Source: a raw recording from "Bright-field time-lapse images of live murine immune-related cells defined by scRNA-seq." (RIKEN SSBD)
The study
The depositors filmed single live mouse cells without labels, isolated each with an automated cell picker and profiled it by single-cell RNA sequencing, which gave its type. One set covers three cell lines (T cell, leukemia, hematopoietic progenitor); another covers primary CD4+ T, CD8+ T and B cells from blood.

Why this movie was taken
It is one of many recordings linking a cell's appearance over time to its sequenced type, and was not chosen for any event. This cell was typed as the leukemia line; the three lines were apparently imaged as a mixture (inferred from the file name). Single greyscale view, one focal plane, Nikon Ti2-E, 20x objective. There is no reporter: brightness is optical contrast and depends on focus. 30 frames, 1 min apart, 0 to 29 min. The 32 x 32 µm crop was enlarged 4x to 400 x 400 px (0.08 µm per pixel as shown), so fine detail is limited. It appears re-centred on the cell in each frame, so travel cannot be measured. Any other cell in view is of unknown type. No treatment or control is recorded; medium, temperature and substrate are unknown.

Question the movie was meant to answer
What do the shape, outline and internal texture of a live leukemia-line cell look like over half an hour, and do they change?

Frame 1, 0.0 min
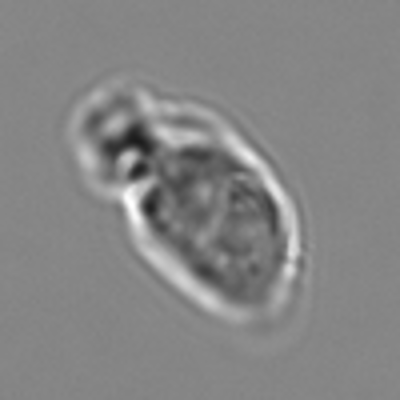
This is a single living mouse leukemia-line cell, a blood-lineage cell that normally grows without firm attachment. Under its membrane, an actin–myosin cortex sets the shape: even tension rounds the cell, while actin assembly at one side and contraction at another polarise it, as known from other leukocytes. A large nucleus usually fills much of such a cell, with mitochondria, vesicles and granules packed around it. The movie asks whether outline and texture, seen only through refractive contrast, hold steady or are remodelled over half an hour, in a cell whose type was later read from its RNA.

At the start the cell is not resting as a sphere. Its body is an oval of about 18 by 12 µm with a sharp, continuous edge, which suggests an intact membrane. A knob roughly 8 µm across joins one end at a narrow neck and holds strongly refractile, dense material, perhaps vesicles or granules. It could be a uropod-like rear, a large bleb, or a small neighbouring cell or apoptotic fragment stuck on. The opposite end has a fainter, softer margin, possibly a thin protrusion. The mottled interior probably combines nucleus and organelles, but no nuclear boundary is certain. One frame cannot show whether the cell is migrating.

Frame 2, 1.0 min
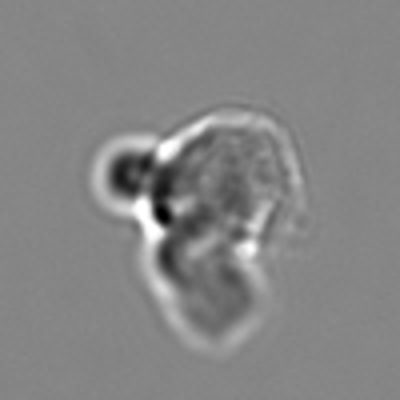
The cell is actively remodelling its cortex. Within one minute the smooth oval body has become two broad lobes, about 12 and 9 µm wide, joined by a waist of roughly 7 µm. A shape change of several micrometres at this speed fits amoeboid movement in other leukocytes, where actin assembly or internal pressure pushes out a lobe while myosin tightens the cortex elsewhere. Here, a contracted waist with cytoplasm displaced to either side is the probable explanation. A cleavage furrow is less likely, because the smooth oval lacked the rounding expected before division. Tumbling of a loosely attached cell could also add to the change.

The larger lobe has a thin, faint margin on the side away from the knob, possibly a flat actin-rich sheet. The knob stays attached but is smaller and rounder, partly perhaps through focus. Its persistence suits a uropod-like rear, though a stuck neighbour or fragment remains possible. The sharp outline still suggests an intact membrane.

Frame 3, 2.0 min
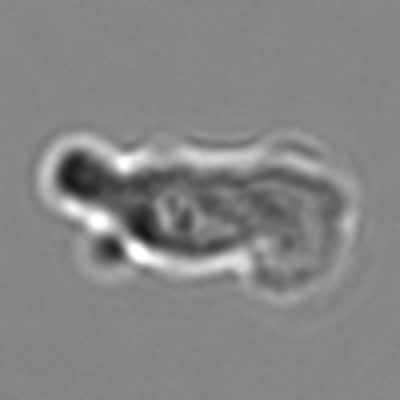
The cell has stretched into a single polarised axis about 25 µm long, with a trunk roughly 8 µm wide, so the two-lobed shape was transient. The waist has disappeared rather than deepened, which further weakens the division reading. The knob now runs into the trunk through a broad neck with no visible boundary, favouring a uropod-like rear of the same cell over a stuck neighbour. At the other end, the cell spreads into a lobe about 12 µm across with a faint, thin rim, probably an actin-rich leading edge. In other leukocytes, myosin contraction along the sides and rear drives cytoplasm into such a front. Travel is not measurable here, so migration remains an inference.

A small round body, about 2–3 µm across, now sits beside the neck. It may be a pressure-driven bleb where cortex and membrane separated, or an attached fragment. Ring-like texture in the trunk could be vesicles or a folded nucleus, though focus also affects it.

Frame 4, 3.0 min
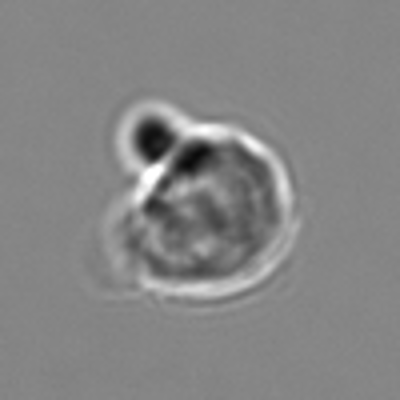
The cell has given up its elongated axis and pulled itself into a compact body about 12–13 µm across within one minute. Probably the front lost its hold and myosin tension across the cortex, no longer opposed by protrusion, drew the cytoplasm together. The smooth outline and mottled interior remain, so this looks like reversible retraction rather than collapse or lysis.

Polarity is not wholly lost. A faint, ruffled fringe about 3 µm wide extends from the margin, now about 70° round the body from the knob rather than opposite it. It may be a new thin actin-rich protrusion, though rotation of the cell could also explain its position.

The knob has become a dense sphere with a core about 3 µm across, separated from the body by a sharp boundary. A rear pinched at its neck would look like this, and another cell of the same line forms a similar dense knob at its rear, so a uropod remains the best reading, with a bleb or an attached fragment still possible. The smaller body is no longer distinct, and either one could be the sphere seen now.

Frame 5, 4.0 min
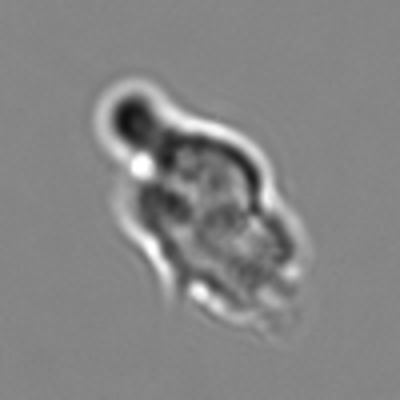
The cell has re-polarised, turning the compact body of a minute ago back into an axis about 25 µm long, knob included. The rounding was therefore a reversible retraction, and the cortex can still be remodelled. Opposite the knob, the smooth edge has given way to a thin, ragged margin with small folds, probably actin-driven ruffling at a new front. Shallow indentations on both flanks behind it may mark cortical contraction pushing cytoplasm forward, or simply the base of the new lobe. The fringe beside the knob is now reduced to a narrow flap along one flank, so protrusion seems to have shifted to the far end, although the cell could also have turned.

The knob again joins the body through a neck with no visible boundary. This second apparent merging makes a pinched, uropod-like rear more likely than a stuck fragment, but overlap or focus could mimic continuity. The compact, highly refractile spot in the neck's notch may be a vesicle, a small bleb or light focused by the curved surface.

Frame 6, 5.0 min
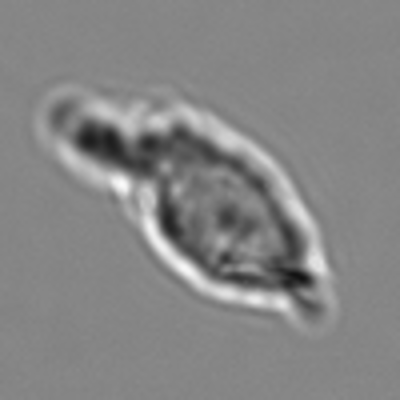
The cell keeps its long axis but changes what it does at both ends. The ragged margin opposite the knob did not grow into a stable front: within a minute its folds have drawn into a taper ending in a small rounded lobe 2–3 µm wide. Probably the thin protrusion collapsed while the tip stayed anchored, or cortical tension narrowed it. The flank indentations have smoothed out, leaving a spindle-shaped body about 16 by 11 µm.

The knob has stretched into an arm about 9 µm long, with dense contents near the neck and a paler, rounded tip, and total length has grown to about 28 µm. This deformation favours a part of the cell over a rigid stuck fragment, though the tip could be a separate small body. An arm that lengthens could be a protrusion, but it also fits a rear that stays stuck while the body pulls away, as happens to anchored neutrophil tails (PMC3808352). Stretching alone therefore does not show which end leads.

The more even oval interior with darker spots could be a nucleus with nucleoli or condensed chromatin, but focus may have shifted.

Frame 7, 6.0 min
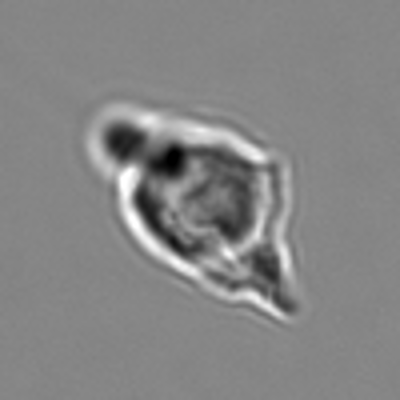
The cell is pulling in its arm while spreading a thin margin at the other end. Overall length has dropped from about 28 to 22 µm, nearly all on the arm side: a rounded stub about 4 µm wide remains, and a dense mass now lies inside the body at its base. A faint, straight thread now runs outward from the stub to the edge of the view, roughly along the line the arm had taken. It is probably a retraction fibre, the thin membrane strand that migrating cells leave in their wake (PMC9786993). The arm's contents were probably drawn back with the retracting cortex, so the stub is most likely the cell's own contractile rear, though an attached body with its own strand is not excluded.

At the opposite end, the small rounded lobe has become a pointed, broad-based tip. A thin sheet about 2 µm wide runs from it along one flank to a new corner, with a slightly concave edge. In adherent cells such edges form where membrane is pulled taut between anchored points, so there may be weak attachment here, though a tilted fold could look similar.

The dark spots have given way to curved folds, so I trust the nucleolus reading less; a folded nucleus or focus shift is possible.

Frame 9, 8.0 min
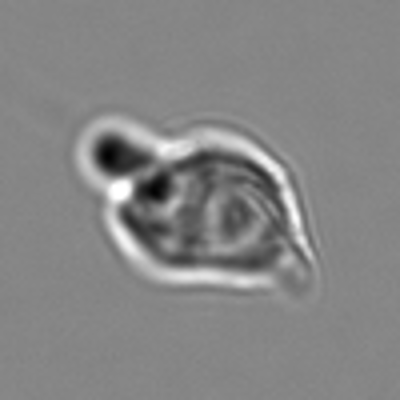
The cell has withdrawn its flank sheet and gathered its far-side protrusion into one tip, so the broad margin at 6 min was short-lived. By 7 min the corner and concave edge had gone, leaving a rounded, teardrop-like body with a narrow taper. Any attachment at that corner probably let go as cortical tension smoothed the flank. By 8 min the taper had shortened into a small, pale lobe 2–3 µm wide, perhaps a thin protrusion or bleb, and the opposite flank had straightened. Curved lines running toward the tip suggest folded membrane or cortex under strain, though optical fringes add to them.

Arm retraction has stalled. The knob persists as a dense, pear-shaped body about 5 µm long, its narrow side toward the neck, and the thread still leads from its outer face beyond the view, so the cell is probably tethered there. Other cells of this line, filmed the same way, trail such threads from one end while a ragged front works at the other. This favours a uropod-like rear, although a paler band between the knob and the dense mass inside the cell keeps an attached body possible.

A pale ring about 5 µm across now surrounds a darker centre, perhaps a vacuole or nuclear fold; one focal plane cannot decide.

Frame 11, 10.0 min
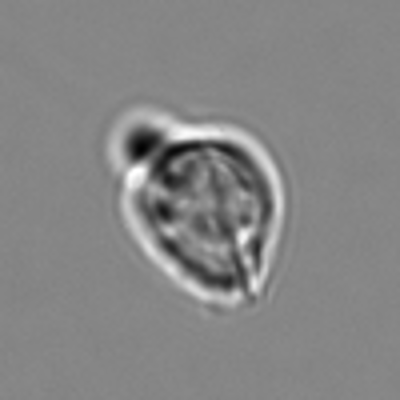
The cell is pulling itself in again, with its tip reeled back and its flanks rounded. End-to-end length falls from about 21 to 18 µm, mostly by 9 min, when the pale lobe at the tip is already gone. By 10 min the body is a smooth teardrop roughly 14 by 12 µm, probably drawn in by cortical tension while a residual anchor keeps the tip pointed.

The curved lines toward the tip have gathered into a straight ridge, about 5 µm long by 10 min. This is probably membrane and cortex folding as the sheet retracts, or a stiff fibre under tension, since slack surface must fold as the cell shortens.

The knob sits closer to the body and its dense core is slightly smaller, about 3 µm, so withdrawal may have resumed, though focus could contribute. The thread from its outer side is still present, so the rear is probably still tethered as the body shortens. The mass inside the neck stays compact at 9 min, then appears as two weaker spots, suggesting clustered vesicles or granules dispersing. The pale ring is lost, weakening the vacuole reading.

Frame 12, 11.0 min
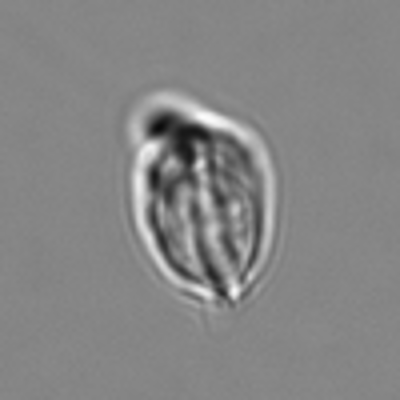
The cell is drawing the knob into its body while its surface or interior becomes aligned along the long axis. Between 10 and 11 min the neck notch fills on one flank and the knob becomes a low shoulder continuous with the body, which narrows from about 12.5 to 11 µm. This third apparent merging favours the knob being a contractile rear of the same cell, though a turn could hide an attached body behind the edge.

The short ridge at the tip has become several roughly parallel ridges, the longest about 11 µm, converging on the tip and nearly reaching the knob. Probably membrane and cortex are pleating lengthwise as the cell narrows around a still-held tip; a folded nucleus or cytoskeletal bundles could look similar, and focus may add contrast.

Dense material again forms one mass at the knob's base, so my suggestion at 10 min that granules were dispersing now looks doubtful. The intact edge argues against lysis.

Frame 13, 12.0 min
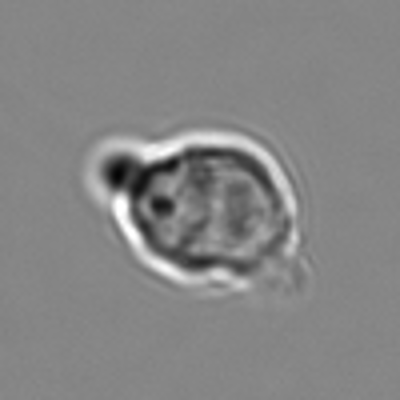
The cell has let go of its pinched tip and reopened that end as a thin protrusion. The lengthwise ridges disappear within one minute, and a faint, ragged sheet about 4–5 µm wide replaces the point they converged on. Probably the anchor released or new actin assembly spread the tip, unfolding pleated membrane. Such rapid loss favours surface folds under strain over stable fibres or a permanently folded nucleus, though focus may also have shifted. The knob-to-tip axis has swung by roughly 40°, while the faint thread leaving the knob keeps nearly the same heading, so the body probably pivoted about a tethered rear.

The knob is again a distinct, dense sphere at a narrow neck, so the withdrawal I described at 11 min was not sustained and may have been partly overlap. The thread still points at it, which favours a contractile rear over an attached body. Dense material now lines the cortex by the neck, with a separate round spot about 2 µm across deeper inside, perhaps a vesicle or granule cluster. The mottled areas beyond it could include the nucleus, but no nuclear boundary is certain.

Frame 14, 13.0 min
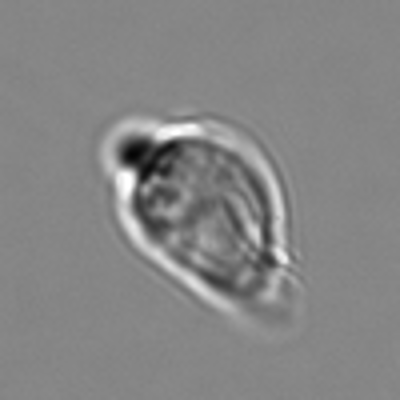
The cell is stretching toward its thin protrusion again and filling it out. The ragged sheet has become a smooth, rounded, pale lobe about 5–6 µm wide, while the body behind it tapers and one flank straightens. Probably actin assembly or cytoplasmic pressure pushes the lobe outward as flank tension narrows the body, though an inflating bleb or a tilted sheet could look similar.

Ridges about 6 µm long have returned on the opposite flank, converging on a dense point at one corner of the lobe's base. That corner may be a local anchor or pinch, pleating the membrane and cortex. Their return beside an open protrusion means opening that end alone does not remove them, so my link at 12 min between anchor release and unfolding was too simple.

The knob remains dense and attached at the pole opposite the lobe, where a tethered rear is expected. The single spot near it has given way to an irregular cluster, perhaps rearranged vesicles or granules, or a focus change.

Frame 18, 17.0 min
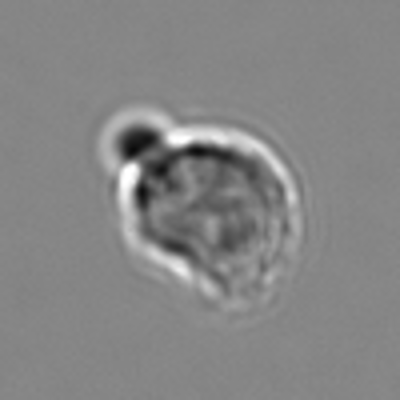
The cell repeatedly gathers and reopens the protrusion at the end away from the knob, so fast that every frame shows a different form. The pale lobe narrows by 14 min to a dense spike emerging by the pinched corner, broadens at 15 min into a pale wedge, and narrows at 16 min to a stalk about 2–3 µm wide. By 17 min the stalk is gone and a faint, ragged margin curves around a body 12–13 µm wide. One image a minute cannot give the true rhythm, which may be faster. Probably actin-driven spreading alternates with cortical contraction at one persistent site. Alternatively, the cell rolls about its long axis, showing one thin sheet first edge-on, then face-on; this could also explain some earlier opening and closing.

Total length falls only from about 20 to 19 µm, so the cell shows no sustained elongation. The knob stays at its end throughout, favouring a stable cell axis. Its thread is hard to follow from 16 min, so the tether may have let go, thinned or left focus. Dense clumps inside its neck at 16 min are weaker at 17 min, and a pale arc deeper inside disappears; organelle movement, cell turning or focus could explain both.

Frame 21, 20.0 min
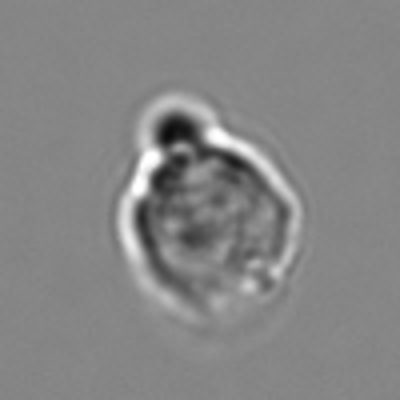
The cell briefly runs two protrusions at once, then falls back to one. At 18 min the body fans out from the knob: the flank beside it turns concave and two faint, thin corners spread about 17 µm apart, joined by a nearly straight edge. Probably actin assembly or pressure pushed out a broad front while tension pulled the flanks in. By 19 min the new corner has gone and the body is rounded, with a ragged patch left at the older site. By 20 min a faint lobe reopens opposite the knob. Neutrophil-like cells also run competing fronts and then commit to one (PMC10150694).

My single-site reading at 17 min was therefore too narrow, and rolling alone hardly explains the concave flank. The refractile grains at the lobe's edge may be membrane folded during retraction, or small blebs.

The knob merges into a shoulder at 18 min, then separates again, as a deformable rear would. A pale arc now divides it from a dense spot inside the neck, perhaps a vesicle, so continuity is not proved.

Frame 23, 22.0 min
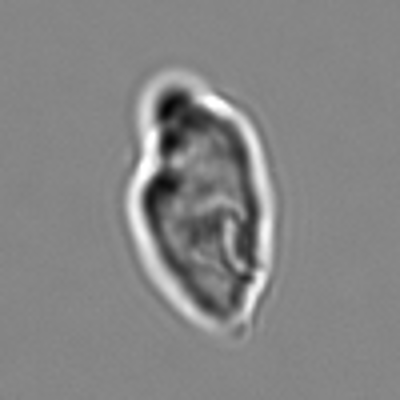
The cell is squeezing its flanks in and lengthening while its thin front closes, so elongation here does not depend on a broad protrusion. The body narrows steadily from about 14.5 to 11.5 µm, but length rises to roughly 22 µm mainly in the second minute, after the faint lobe has shrunk to a ragged patch; only a nub under 2 µm wide remains. Cortical tension probably displaces cytoplasm lengthwise, although the cell turning onto a narrower side could look similar.

Curved ridges return by 22 min, one about 4–5 µm long ending at a notch in the flank near the tip. This again links narrowing with folding, but another arc crosses the body, so lengthwise pleating alone is too simple; a nuclear fold remains possible.

The knob flattens into a cap, then blends into a broad shoulder. Dense material gathered beside its neck at 21 min appears as separate spots along an indented flank at 22 min, perhaps vesicles or granules displaced by contraction, or shadowing from the curved edge.

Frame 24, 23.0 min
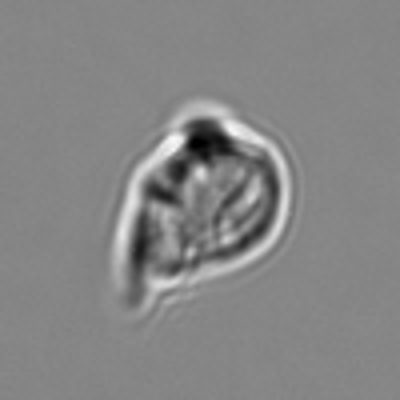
The cell has reversed its elongation within a minute, shortening from about 22 to 17–18 µm as one flank swells into a smooth curve. The knob-to-front axis swings by about 40° at the same time. Probably the tip lost its hold and cortical tension pulled the cytoplasm back into a compact body, which either turned or began a new front beside the old one. Retraction is uneven: along the other flank, a dense band about 9 µm long continues beyond the body as a blunt process about 3 µm long and 2 µm wide. It may be a contracted remnant of the front still anchored at its end, a new protrusion, or a thin sheet seen edge-on. A faint fringe at its base fits a sheet.

Several roughly parallel ridges, about 4–5 µm long, now cross the swollen side. Folding here accompanies shortening and widening, so my link at 22 min between ridges and narrowing was too restrictive; slack surface after retraction fits better, though a nuclear fold remains possible.

The knob has flattened into a dense cap without a neck. This again suits a contractile rear, but an end-on view could hide an attached body.

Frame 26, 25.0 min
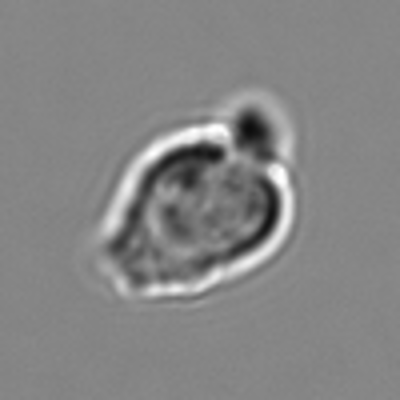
The cell finishes pulling in its side process, then reopens the same end as a broader lobe. By 24 min the process is gone, leaving a smooth oval about 12 µm wide with a short, ragged fringe and ridges converging on the fringe's base. The knob-to-front axis turns a further 25° or so in that minute, then holds. A separate small body would hardly vanish this way, so the process was probably retracting front, drawn in by cortical tension. By 25 min the fringe has become a blunt, granular-looking extension about 4 µm wide at its tip, and the ridges are lost. As at 12 min, renewed spreading may have taken up slack membrane, though the thicker, darker edge suggests focus or cell height also changed.

With the ridges gone, a rounded, more even region about 9 µm across appears, partly bordered by a pale arc. This could be the nucleus, with organelles pushed toward the lobe, but its boundary is incomplete.

The knob rises from a dense cap into a distinct body again, separated by a pale neck, which fits a rear that deforms without proving it.

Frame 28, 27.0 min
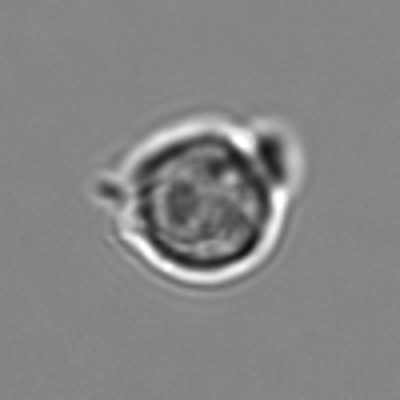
The cell first gathers its blunt lobe to a point, then rounds up. By 26 min one side of the lobe has drawn in, leaving a taper ending in a small round tip just over 1 µm across, while total length rises slightly, to about 21 µm. By 27 min the cell has shortened to about 17 µm, and the body is nearly circular, about 13 µm across. A thin process about 2–3 µm long remains, probably a contracted remnant of the front as cortical tension pulls in the rest. The knob-to-process axis has swung by roughly 30°, so the cell may also have turned.

Paired ridges about 6 µm long converge on the base of the taper at 26 min, then give way to faint curved lines near the margin at 27 min. My slack-surface reading at 23 min was therefore incomplete: local pull toward a tip probably helps align the folds.

A dense mass inside the neck appears at 26 min and is gone at 27 min, perhaps moving organelles or a focus effect. The knob flattens into a cap again. The rounded interior could be nucleus, but its boundary remains uncertain.

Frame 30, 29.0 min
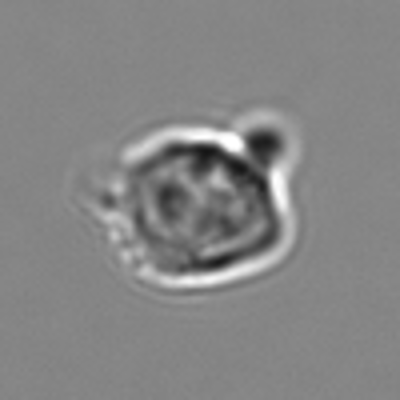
The cell reopens its front from the narrow remnant and ends the movie still remodelling. By 28 min a pale, thin lobe about 5 µm wide replaces the process. By 29 min it has faded to a wispy sheet, while grainy edge folds spread beside it, making the active margin about 9 µm wide. Probably actin-driven spreading is broadening this end as the older part thins or withdraws, though turning could expose more of one sheet. The body also loses its roundness: its flank beside the knob flattens and a blunt corner forms, suggesting uneven cortical tension.

Dense material bridges body and knob at 28 min, then the knob is a distinct sphere again, most likely the cell's own rear, although its continuity is not proved. A pale arc inside the far flank persists for both minutes, possibly nuclear edge.

Over half an hour, outline and texture therefore change within minutes, but protrusion keeps returning mainly opposite the knob. The cell shows neither division nor lysis; whether it migrated during the movie remains unknown.

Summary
This leukemia-line cell keeps remodelling an actin–myosin cortex, as inferred from its shape. Protrusion opens one end, probably by actin assembly or internal pressure, and cortical tension then gathers it back. It starts as an oval with a dense knob at one end, becomes two-lobed at 1 min, an axis about 25 µm long at 2 min and compact at 3 min, then re-elongates to about 28 µm by 5 min. When the stretched arm at the knob end shortens at 6 min, a faint thread is left running outward from the knob, and it can be followed until about 15 min. The opposite end then dominates. It tapers to a point by 10–11 min beneath lengthwise ridges, reopens at 12 min, and changes between sheet, spike and rounded edge through 17 min. A broad, two-cornered front appears at 18 min and is lost at 19 min. The cell narrows to 22 min, shortens and turns sharply at 23–24 min, reopens at 25 min, rounds at 27 min and spreads a ragged margin again by 29 min. No division or lysis is seen.

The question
The movie answers this partly. The cell's shape and outline clearly change: it is an oval with a knob at 0 min, a spindle with an arm at 5 min, a ridged teardrop at 11 min, a narrow body at 22 min and a blunt, rounded body with a ragged front at 29 min. It covers about a fifth less area from 6 min on, partly perhaps through focus. A mostly sharp outline and a knob at one end recur throughout. Texture also changes, with dark spots at 5 min, ridges at 11 min and arcs at 22 and 29 min, but one focal plane cannot separate organelle movement from turning or focus. The nucleus is never certain, and re-centring hides travel. Three other cells of this line also show ragged fronts and rear threads, whereas one T-line and one progenitor-line cell stay nearly round, but so few cells cannot show which features mark the leukemia type.

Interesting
1. The knob is probably a uropod-like rear, held for a time by a retraction fibre. It stretches into an arm at 5 min, blends into a shoulder at 11 min and, when separate, keeps a dense core of about 2.5–3.5 µm; its 8 µm outline at 0 min is partly blur. The thread leaves the knob, and other cells of this line trail threads from the rear. Confidence is moderate, since an attached body with its own strand could look similar. Membrane dye, cytoplasmic GFP with photobleaching, annexin V and z-stacks would test continuity and origin.

2. Ridges converge on the gathered tip at 10–11 min, when the cell covers its smallest area, and vanish at 12 min, but other ridges accompany an open front or a swollen body. They may be surface folds storing spare membrane; confidence is moderate to low. The micro-ridges proposed as a membrane reserve in neutrophils are too small for light microscopy (PMC5575107), so these would be larger pleats. Fast confocal imaging of membrane, F-actin and nucleus would separate them from nuclear folds.

3. The knob-to-front axis turns by roughly 80° between 22 and 29 min, most of it by 24 min, and much more than its net change before. A swing of about 40° at 12 min left the thread's heading nearly unchanged, which fits pivoting about a tethered rear. No clear thread is seen during the later turn, so release of the tether, steering or drift are all possible. Uncropped tracking, adhesion imaging and myosin inhibition would help.

